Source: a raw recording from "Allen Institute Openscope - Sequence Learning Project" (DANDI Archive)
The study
Head-fixed mice on a running wheel passively watch three 2 s greyscale natural movie clips (A, B, C) while two-photon microscopy images four visual cortical areas at two depths each. Random-order sessions come before and after training in the fixed order A-B-C. The study asks whether cortical neurons come to predict a learned sequence, and whether this is common to several areas.

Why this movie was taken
It is one of many recordings, not chosen for its content: repeats 72-82 of 500, about 7 min into a session with no earlier A-B-C training on record. Awake male mouse 695164, 139 days old, Cux2-CreERT2;Camk2a-tTA;Ai93(TITL-GCaMP6f); primary visual cortex (V1), 173 µm deep. GCaMP6f in upper-layer excitatory neurons brightens when a cell fires. Left: fluorescence, fixed contrast. Right: same field as dF/F against each pixel's median in this clip, black 0% to white +67%; flickering speckle is noise. 142 frames, about 0.42 s apart, 0-59.32 s; pixels 1.17 µm. Clips run back to back: A starts at -1.2, 4.8, 10.8 s and every 6 s to 58.8 s; B follows 2 s and C 4 s after each A. Mean running speed is 10, 14 and 4 cm/s in the 3 s bins from 42, 45 and 48 s, otherwise 0-2 cm/s. Four raw frames are averaged per frame, so fast events blur; smoothed, cropped and motion-corrected by the authors. Always-active cells are muted at right. The authors' cell segmentation failed here. No bleaching correction; view may be rotated or mirrored.

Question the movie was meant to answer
Which cells, if any, change brightness, when, and does this relate to the clips, their order or running?

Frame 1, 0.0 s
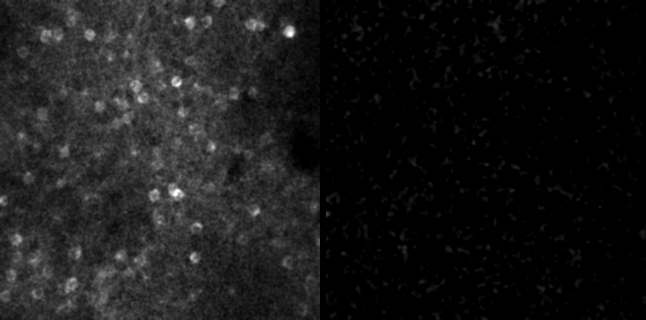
Layer 2/3 excitatory neurons of V1 fill this plane, each carrying GCaMP6f in its cytoplasm. Many somata appear as rings because the indicator is largely kept out of the nucleus, while the haze between them comes from dendrites, axons and out-of-focus cells. The dark gaps are probably blood vessels or their shadows. When a neuron spikes, calcium enters through voltage-gated channels, binds GCaMP6f and brightens the cell within about a tenth of a second. The signal then halves in roughly 0.15-0.35 s in V1 in other work (PMC4177405), longer if spiking continues, so each transient is a delayed, smeared record of firing.

In other work, these cells receive visual drive from layer 4, feedback from higher areas and running-related modulation, and they fire sparsely. The movie asks whether any neuron follows clip A, B or C, their order, or the later run. No earlier A-B-C session is on record, but the mouse has already seen about 70 repeats today, so this is early training rather than a naive baseline.

Clip A is 1.2 s old and the mouse is nearly still. No soma stands out above its own median in dF/F, where only speckle appears, so the population looks quiet. The few brightest somata, including a nearly filled one, are not above their usual level; they may express more indicator or be persistently active, which one frame cannot separate.

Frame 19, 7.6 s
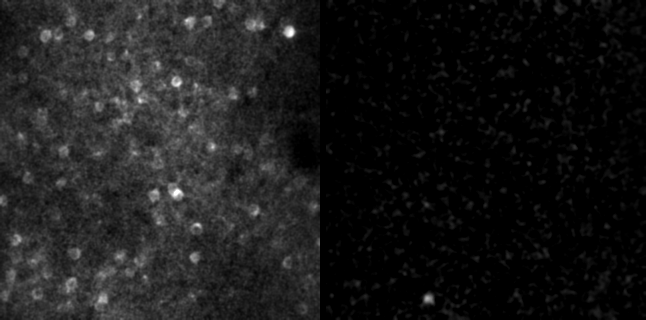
A few scattered layer 2/3 neurons now fire in brief bursts while the rest of the plane stays near baseline, which fits sparse coding in V1. During B, GCaMP6f brightens in a soma at the lower edge from 1.7 to 2.5 s, fills a lower-left soma at 2.1 s, 1.3 s into B, and lights an upper-left soma at 2.5 s. The weaker patch beside that last cell was already active at 2.1 s, so it is a neighbour rather than a dendrite. During C, a lower-left-edge soma rises modestly at 3.8 s, and an upper-central soma flares by about 80% at 4.2 s, 1.4 s into C, with faint processes that are probably dendrites. Each loses most of its signal within a frame or two, as expected once calcium is cleared.

A then passes almost silently. At 7.6 s, 0.8 s into the next B, the lower-edge cell lights up again, close to the phase at which it began in the first B. Two matching onsets favour drive by a feature of B, though chance remains possible. The mouse is nearly still, so running is an unlikely cause. Nothing yet points to prediction of clip order.

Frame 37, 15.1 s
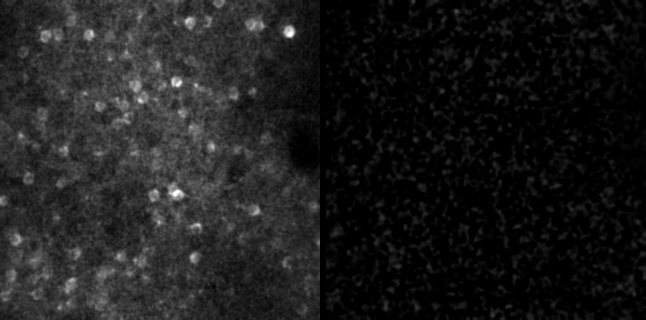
Firing passes through different layer 2/3 neurons during B and C, several of them repeating the phase at which they fired before. At 8.0 s, 1.2 s into B, the lower-edge cell and the lower-left soma both burst, as they did 1.3 s into the previous B. The upper-left soma repeats as B gives way to C at 8.8 s, beside a baseline-bright upper-central one. C recruits another set: an upper-left-of-centre soma with a process at 9.3 s, then at 9.7 s the lower-left-edge neuron fills out into its dendrites, probably after a burst, while a mid-left soma brightens. By 10.1 s four scattered somata are bright, and a diffuse patch at the left edge may be neuropil.

A lower-right-edge soma fires at 10.9 s, just as A starts, and the rest of A is almost silent. In the next B the lower-edge and lower-left cells do not respond. Only a weak central soma at 13.5 s and, at 14.7 s, 1.9 s into B, a weak upper-left one with an upper-right partner appear. These cells therefore seem to be visually driven but unreliable from repeat to repeat, and chance alone fits less well now that three have matched. The mouse remains nearly still, and nothing indicates order prediction.

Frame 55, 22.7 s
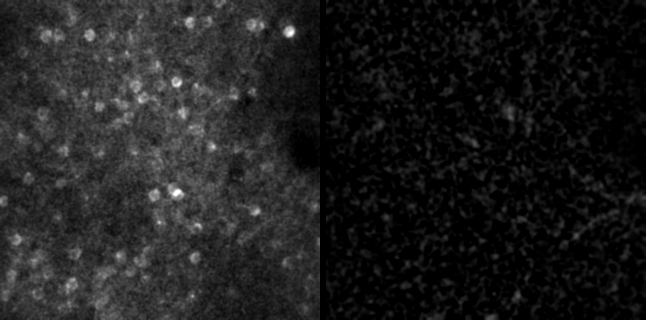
Sparse firing returns, densest in C and late B. At 15.6 s, 0.8 s into C, a right-side soma beside the dark vessel-like gap roughly doubles its GCaMP6f signal, while the mid-left soma that fired 0.9 s into the previous C and a central one brighten. By 16.4 s weaker signals remain in a left-side soma and in a lower-edge spot, which lies about 75 µm from the earlier lower-edge cell and is a different neuron. The left-side soma stays faintly raised at 17.7 s, early in A.

A bottom-left pair lights up at 18.9 s; B is only 0.1 s old, so those spikes may belong to late A. A right-edge soma brightens at 20.2 s. At 20.6 s, 1.8 s into B, the upper-left soma fires late in B for the fourth repeat running, together with the upper-right soma that joined it at 14.7 s. At 21.5 s, 0.7 s into C, several somata are active, the strongest near the bottom left. By 22.7 s they have faded, an upper-central soma brightens modestly and a faint oblique streak, perhaps a dendrite or axon, appears.

Four late-B responses in a row make the upper-left soma the first convincing case of clip-locked firing. Fixed order cannot yet separate B drive from anticipation of C. Running cannot explain it.

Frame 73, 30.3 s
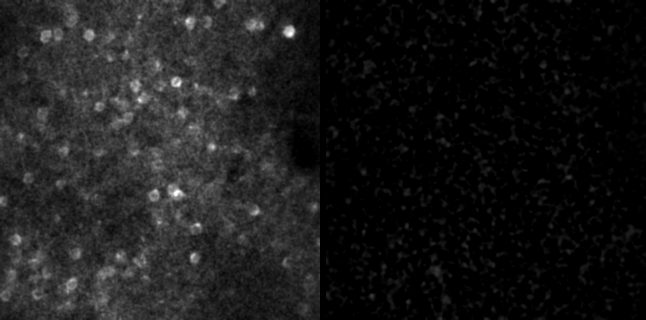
Layer 2/3 stays sparse, with individual neurons firing at clip phases some of them have used before, and one reveals its dendrites. Mid-A is nearly silent at 24.0 s and a weak lower-left patch appears at 25.2 s. At 26.5 s, 1.7 s into B, the upper-left soma fires for the fifth late B in a row, again with its weaker upper-right partner. At 27.3 s, 0.5 s into C, another upper-right soma flares, the strongest transient here, alongside a central cell with a process. After a lull at 27.8 s, the upper-left soma brightens weakly again at 28.2 s, 1.4 s into C, close to the late-C phase at which it also rose at 22.3 s.

At 29.0 s GCaMP6f fills an upper-central soma and several dendrites radiating from it. This probably reflects a burst, with backpropagating spikes opening dendritic calcium channels. A neighbour, a right-side cell and a spot near the bottom also brighten; by 30.3 s all are near baseline.

The upper-central and right-side cells were weakly bright at 23.1 s as well, so both recur 0.2-0.3 s after A onset. Late C, A onset or anticipation of A could each explain them. Running remains minimal.

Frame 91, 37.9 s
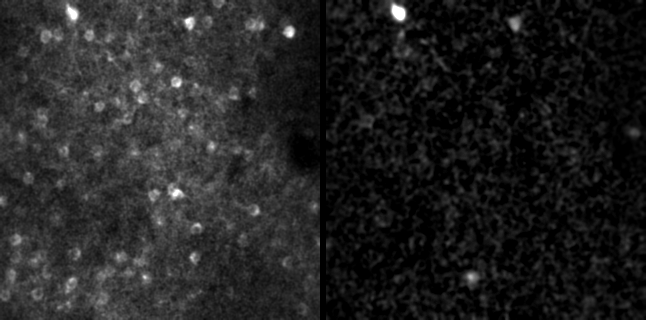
Single neurons and small groups of layer 2/3 cells fire at their own clip phases, with silence again through most of A. A right-side cell is weakly bright at 31.1-31.6 s, then at 32.0 s, 1.2 s into B, an upper-right soma fills with GCaMP6f out into its dendrites, probably after a burst, and stays bright for one more frame. The upper-left soma rises weakly at 32.8 s, on the B-to-C boundary, returns to baseline, and rises again at 34.1 s, 1.3 s into C. These are two separate responses. Around 33.7 s, 0.9 s into C, a neighbour near the upper-left corner, the mid-left and bottom-left somata and the right-side soma beside the vessel-like gap brighten together; all but the corner cell had fired near this C phase before.

The upper-central and right-side cells fire again 0.1 s into A at 34.9 s, then A is quiet. The bottom-left pair returns at 37.0 s, 0.2 s into B. A soma at the upper-left edge fills with GCaMP6f from 37.4 s and peaks at 37.9 s, 1.1 s into B, with a faint oblique streak that may be its dendrite. The weaker, diffuse rise around it probably reflects shared input to many dendrites and axons; fine structure in the plane is unchanged, so a focus shift is unlikely. Running is still minimal.

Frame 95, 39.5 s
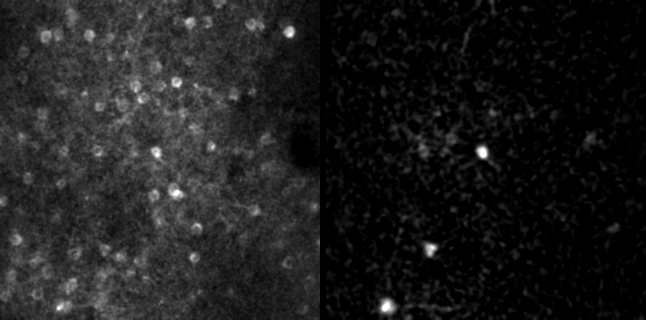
Activity passes from cell to cell across layer 2/3 as B gives way to C, with each neuron bright for only a frame or two. The cell at the upper-left edge fades by 38.3 s, while a rounded patch beside it outlasts it, so that patch is probably a neighbouring, perhaps out-of-focus, neuron. A right-edge cell peaks at 38.3 s, 1.5 s into B, the phase at which it fired at 20.2 s. The upper-left soma flares at 38.7 s, 1.9 s into B, and has nearly faded by 39.1 s, suggesting a short burst followed by rapid calcium clearance.

A lower-left soma starts rising at 39.1 s. By 39.5 s, 0.7 s into C, it is brighter, joined by the bottom-left soma and a central one with a short process, probably a dendrite. The bottom-left cell also fired 0.5-0.9 s into C at 9.3, 21.5 and 33.7 s.

The upper-left soma has now fired late in all seven Bs of this clip, weakly in some. That establishes a phase-locked response, although fixed order cannot exclude anticipation of C. The diffuse rise vanished within one frame, weakening the arousal reading. Running remains minimal.

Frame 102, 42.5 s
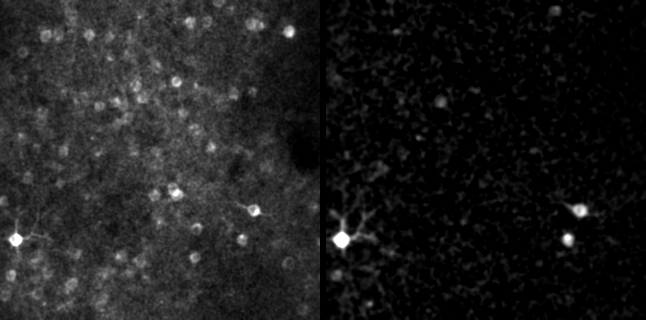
Layer 2/3 continues to fire one or two cells at a time, then a stronger burst appears around the start of running. The three cells active in C at 39.5 s have lost most of their signal by 40.0 s. At 40.4 s, 1.6 s into C, the upper-left soma flares again; this is the same neuron that fires late in B, and it has risen late in C in four repeats running, so it answers two parts of the sequence. An upper-central soma joins it, as it has late in several Cs. At 41.2 s, 0.4 s into A, the other upper-central soma brightens with short radiating dendrites, its fourth A onset in a row, which favours drive by late C or A onset but cannot exclude anticipation.

After near-silence at 42.1 s, the lower-left-edge soma fills with GCaMP6f out into its branching dendrites at 42.5 s, probably a high-rate burst. It burst similarly 0.9 s into C at 9.7 s, when the mouse was still. Two lower-right somata light up too, one with processes. Late A has been nearly silent in every earlier repeat here, so clip drive alone is a poor explanation; the mouse runs in this 3 s bin, and arousal or locomotor input has probably raised their gain, although most cells stay quiet.

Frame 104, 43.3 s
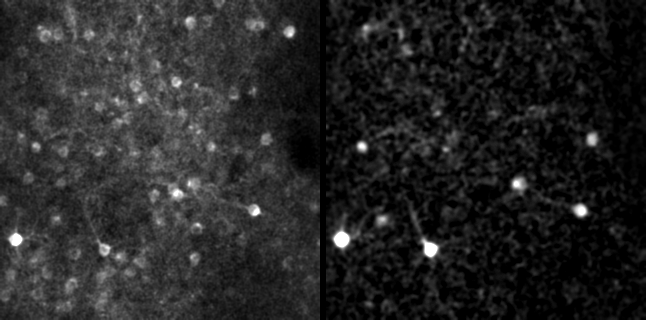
Firing in layer 2/3 becomes denser and more sustained as the mouse runs and A gives way to B. The lower-left-edge soma stays strongly bright through 43.3 s while its dendrites fade, so it probably kept spiking, at a lower rate. One lower-right soma returns to baseline by 42.9 s; its neighbour strengthens then, with calcium visible in its processes, and weakens by 43.3 s. A soma higher on the left also peaks at 42.9 s, only 0.1 s into B, so its spikes may belong to late A.

At 43.3 s, 0.5 s into B, a lower-left neuron fills with GCaMP6f along a long process, probably a dendrite, while a central soma and the right-side soma beside the vessel-like gap brighten. The right-side cell fired 0.8-0.9 s into C before, so this is away from its usual phase.

Some fourteen sites are now active, against no more than about five around any earlier A-to-B change, so clip drive alone does not account for it. Locomotor or arousal gain is the likelier addition, though this is a single run. The diffuse signal has risen by nearly a tenth and the plane's fine structure differs slightly from its usual state, so a small focus shift during running may add to the weaker signals, though hardly the strongest bursts.

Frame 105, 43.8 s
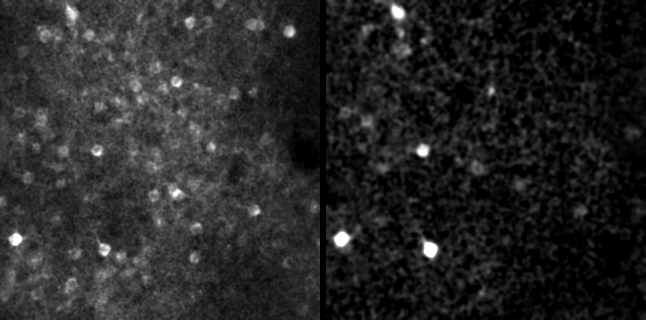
Layer 2/3 keeps up its denser firing 1.0 s into B, but different neurons are carrying it. The lower-left-edge soma and the lower-left neuron stay strongly bright, although the latter's long process has mostly dimmed. As before, this suggests somatic calcium sustained by continued but weaker spiking. Meanwhile the soma higher on the left and the central, right-side and lower-right cells drop most of the way to baseline within one frame, as the mid-left soma and the one at the upper-left edge flare.

The upper-left-edge cell filled at 37.9 s too, so it has now fired 1.0-1.1 s into B in two successive repeats, once nearly still and once running. That favours drive by a feature in B over running alone, though it was silent in the five or more Bs before. The mid-left soma, by contrast, had fired 0.9-1.3 s into C in four earlier repeats and never clearly in B, so running may be widening or boosting its response beyond its usual phase.

The diffuse signal is at its highest of the clip here and the plane's fine structure is still slightly altered, so shared neuropil input and a small focus shift both remain possible contributors to weak signals. One running bout still cannot separate locomotor gain from clip drive.

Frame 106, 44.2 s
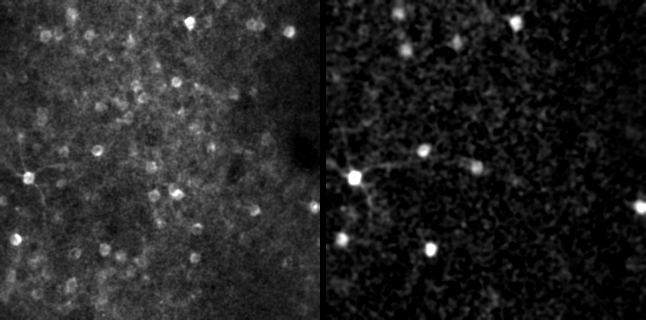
The set of firing layer 2/3 neurons turns over again 1.4 s into B, while the mouse is still in its running bin. A left-side soma that was near baseline at 43.8 s now fills with GCaMP6f, and several dendrites light up with it, one curving roughly 100 µm across the plane. A rise this large within one frame suggests a fresh high-rate burst whose spikes invaded the dendrites. A right-edge soma and an upper one also flare, and a soma left of centre, near the far end of that curved dendrite, brightens; it is not the central cell of 43.3 s, which has gone quiet. The lower-left-edge soma and upper-left-edge cell fade, as does the lower-left neuron more slowly, so their firing has probably slowed or stopped.

The right-edge cell also fired at 20.2 and 38.3 s, so it has now fired 1.4-1.5 s into B in three repeats, two of them nearly still, with no strong response at any other phase so far. That favours drive by a B feature. Running may add gain, but it does not recruit the cells together.

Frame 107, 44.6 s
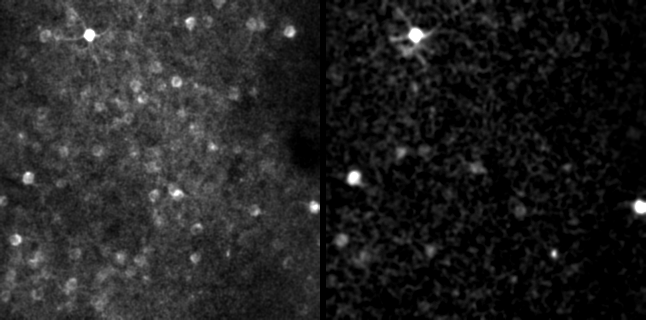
Late in B, 1.8 s after its onset, one layer 2/3 neuron takes over as the strongest firer while most of its predecessors fall silent. The upper-left soma, near baseline at 44.2 s, now fills with GCaMP6f, and several short dendrites radiate from it, so it probably fired a high-rate burst. The weaker patch just below it was already active, so it is more likely a fading neighbour than a dendrite.

This cell has now fired within the last 0.4 s of B, or just past its end, in all eight Bs shown, seven of them nearly still, so running is not required. Fixed order alone cannot separate B drive from anticipation of C. However, in a random-order session in this same field three days earlier, the neuron at this position also fired late in B when grey or a second B followed, so visual drive is sufficient and anticipation is not needed.

The left-side and right-edge somata stay bright, though the former's dendrites dim, fitting weaker continued spiking or slow calcium clearance. A small lower-right spot appears, too small to call a soma.

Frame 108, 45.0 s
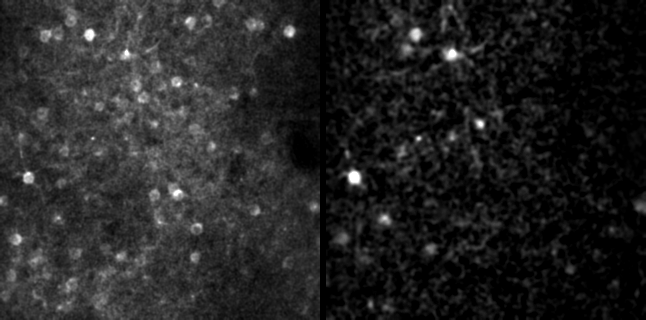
Firing in layer 2/3 passes to new neurons as B gives way to C, while one cell persists. A small soma near the top, right of the fading late-B cell, fills with GCaMP6f, and faint processes, probably its dendrites, extend to both sides, so it likely fired a burst. A small upper-central soma and a lower-left one also brighten. C is only 0.2 s old and each frame averages about 0.4 s, so late B, C onset or anticipation of C could each explain them.

The late-B cell has dimmed and lost its visible dendrites, suggesting that its burst was brief. The patch below it persists, supporting the neighbour reading. The right-edge cell is almost back to baseline, but the left-side soma stays strongly bright with a process faintly visible above it, so it probably kept spiking across the clip change.

Running continues, yet cells still turn over individually, which fits gain on selective inputs better than uniform activation. A small running-related focus shift could contribute to the weakest new structures.

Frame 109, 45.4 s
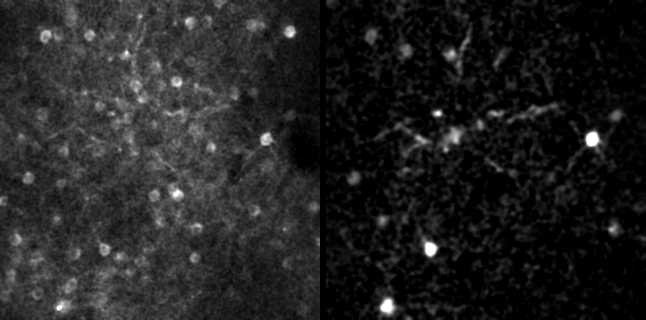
As C reaches 0.6 s, firing in layer 2/3 passes to a new group, including one neuron revealed mainly through its dendrites. Processes fill with GCaMP6f around a diffuse central patch, together spanning roughly 220 µm. Their radial arrangement suggests one bursting cell with its soma just outside the focal plane, although several cells could contribute. A running-related focus shift may help expose the processes.

The right-side soma beside the dark vessel-like gap flares with short dendrites, at the C phase at which it fired at 15.6 and 33.7 s, and the lower-left and bottom-left somata also brighten strongly, probably after bursts. The bottom-left cell has now fired 0.5-0.9 s into C in five repeats (from 9.3 s on), four of them nearly still, so it responds repeatedly to an early-C feature and may simply be boosted by running.

The left-side and small top somata dim sharply within one frame and the late-B cell has nearly vanished, so their firing has probably slowed or stopped. This turnover as running continues favours selective drive with locomotor gain; anticipation remains untested by the fixed order.

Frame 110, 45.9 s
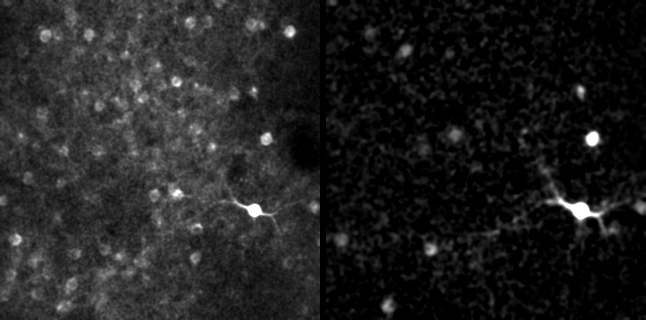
One layer 2/3 neuron now fires the most extensive single-cell burst so far, 1.1 s into C and during running. A lower-right soma at baseline at 45.4 s fills with GCaMP6f, along with thick dendrites on both sides that fork farther out. Backpropagating spikes probably opened dendritic calcium channels. A fainter process well to its left may belong to it or to another cell. The soma was already visible as a ring, so a focus shift cannot explain this. It is the same neuron that burst at 42.5-43.3 s, across the A-to-B change.

The processes around the central patch vanish while a weak rounded core remains, fitting fast dendritic calcium clearance, although refocusing could contribute. The right-side soma stays bright without visible dendrites, probably spiking more weakly; the lower-left and bottom-left cells fade. A small upper-right soma and a right-edge one brighten.

This lower-right neuron was silent through seven repeats while the mouse was still and has burst twice, at different clip phases, during the run. That makes running or arousal its likeliest common factor, although two bursts in one bout cannot show it.

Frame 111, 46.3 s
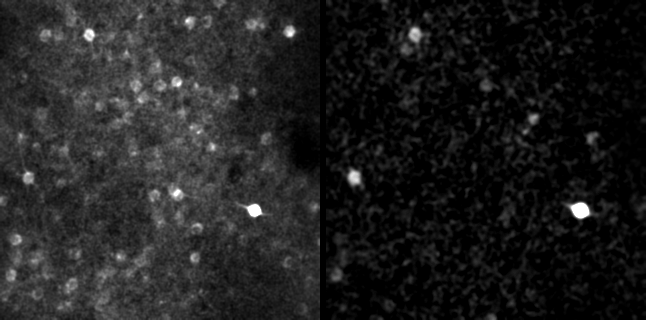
The lower-right neuron's burst is winding down in its dendrites before its soma, 1.5 s into C and with the mouse still running. The forked processes have shrunk within one frame to short stubs, while the soma stays too bright on this scale to tell whether it is falling. Thin dendrites have more membrane per volume, so they clear calcium faster, and weaker continued spiking could also keep the soma filled. The fainter process far to the left vanished too, which fits its belonging to this cell but does not prove it.

The right-side soma drops most of the way to baseline, and the upper-right, right-edge, lower-left and bottom-left cells fade, so their firing has probably slowed or stopped. The left-side soma that burst at 44.2 s, with a thin process above it, fires a second bout, and the upper-left late-B soma brightens. That upper-left cell has now risen 1.3-1.6 s into C in five repeats running, at rest and during the run, so its late-C response is as repeatable as a smaller version of its late-B one.

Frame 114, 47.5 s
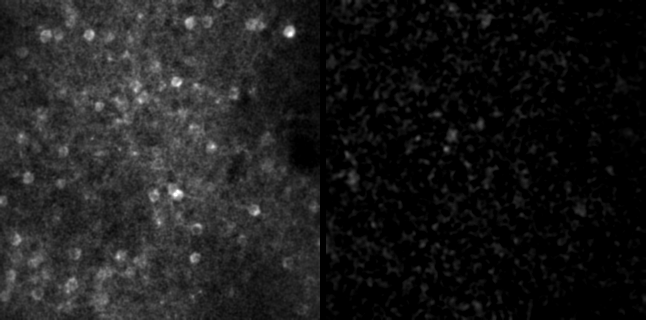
Layer 2/3 falls almost silent as C gives way to A, although this is still the fastest running bin. The lower-right neuron loses its remaining dendritic stubs by 46.7 s. Its soma then dims to a weak glow at 47.1 s and is near baseline at 47.5 s, so its firing has probably stopped and calcium is being pumped out. The soma just below it, which fired with it at 42.5 s, flares strongly at 46.7 s, 1.9 s into C, and is gone one frame later, suggesting a short burst with rapid clearance.

The upper-left soma drops out by 46.7 s, while the patch below it persists for one more frame. The left-side soma fades more slowly, perhaps because it keeps spiking weakly.

By 47.5 s, 0.7 s into A, no clear transient remains. The stretch from about 0.5 to 1.5 s into A has been nearly silent in every earlier repeat too, so the lull fits weak drive by that part of A, and running does not override it, although the mouse could have slowed within the bin. The upper-central cell stays quiet at 47.1 s after four A onsets with a response.

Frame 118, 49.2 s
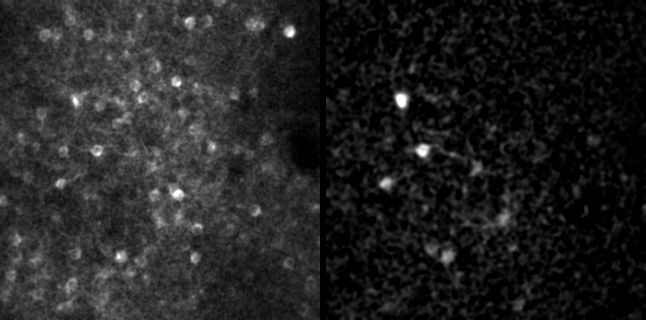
Layer 2/3 firing revives late in A and strengthens as B begins, even though mean speed is only 4 cm/s in this bin, so it does not simply scale with running. The left-side soma brightens weakly at 48.0 s. At 48.4 s, 1.6 s into A, an upper-central and a bottom-left soma light up. Late A was silent before the run, so arousal outlasting the fast running could be lowering the threshold here.

At 48.8 s, as B starts, a compact upper-left soma with a thin process, a lower-central soma and two bottom-left somata are bright. One of those two belongs to the pair seen at 18.9 s. That pair has fired within 0.2 s of B onset at 18.9, 37.0 and 42.9 s and, weakly, now, favouring late-A or B-onset drive, but anticipation of B remains possible.

By 49.2 s, most have faded and another upper-left soma flares, while the mid-left neuron fills with GCaMP6f along a process, probably a dendrite after a burst. Two other left-side and lower-left cells brighten. The diffuse signal and the fine structure change together here, so neuropil input or a small focus shift could contribute, but neither would easily explain the strongest somata.

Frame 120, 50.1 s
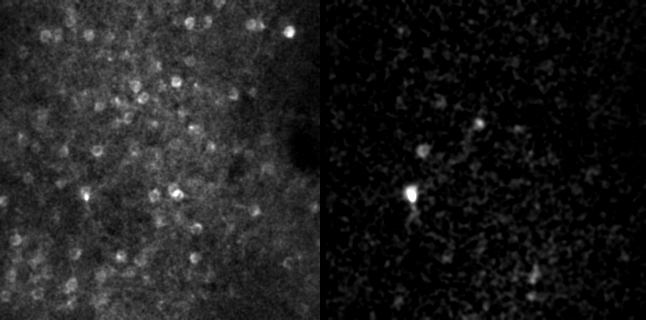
Layer 2/3 hands its firing to new neurons as B continues, and by 50.1 s, 1.3 s after B onset, one cell dominates. The lower-left soma, dark at 49.6 s, now fills with GCaMP6f, and a forked process below it, probably a dendrite, lights up too, so it likely fired a burst. It is the neuron that burst at 2.1 and 8.0 s, 1.2-1.3 s into B both times, so it returns at the same clip phase after six silent Bs: its response is precisely timed but intermittent. A compact upper-central soma flares at 49.6 s and then weakens, while the upper-left soma that flared at 49.2 s fades over two frames.

The mid-left neuron loses its process and more than half its somatic signal by 49.6 s, then holds level at 50.1 s, suggesting a little continued spiking. A bottom-left soma brightens again at 49.6 s and is gone by 50.1 s.

The upper-left-edge cell, active 1.0-1.1 s into B at 37.9 and 43.8 s, stays quiet, so it too is intermittent. Strong bursts at only 4 cm/s again show that fast running is unnecessary.

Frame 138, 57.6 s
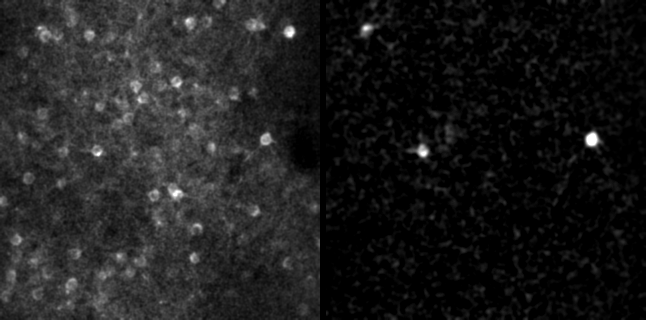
Layer 2/3 returns to sparse, intermittent firing as the mouse becomes nearly still. The dominant lower-left neuron is back to baseline by 51.3 s, 0.5 s into C, when only weak bottom signals remain. At 51.7 s, 0.9 s into C, an upper-left soma flares by about 80% with a process, probably a dendrite, and by 52.6 s several scattered somata brighten. Firing is almost absent at 53.9 s, 1.1 s into A, as in earlier As, and at 55.1 s, early in B. The left-side soma, active in late C, flares again at 56.4 s, 1.6 s into B, near the phase of its 44.2 s burst. The upper-left late-B cell manages only weak rises at the ends of these two Bs, near 50.9 and 56.8 s.

At 57.6 s, 0.8 s into C, the right-side soma beside the vessel-like gap flares, matching 15.6, 33.7 and 45.4 s, and the mid-left cell fires with it, matching 9.7, 15.6 and 33.7 s. Both repeat this C phase with the mouse nearly still, so clip drive explains them and running is not needed. The mid-left cell's B responses at 43.8 and 49.2 s came only during and just after the run. The right-edge cell's silence at 56.4 s shows that its mid-B response is also intermittent.

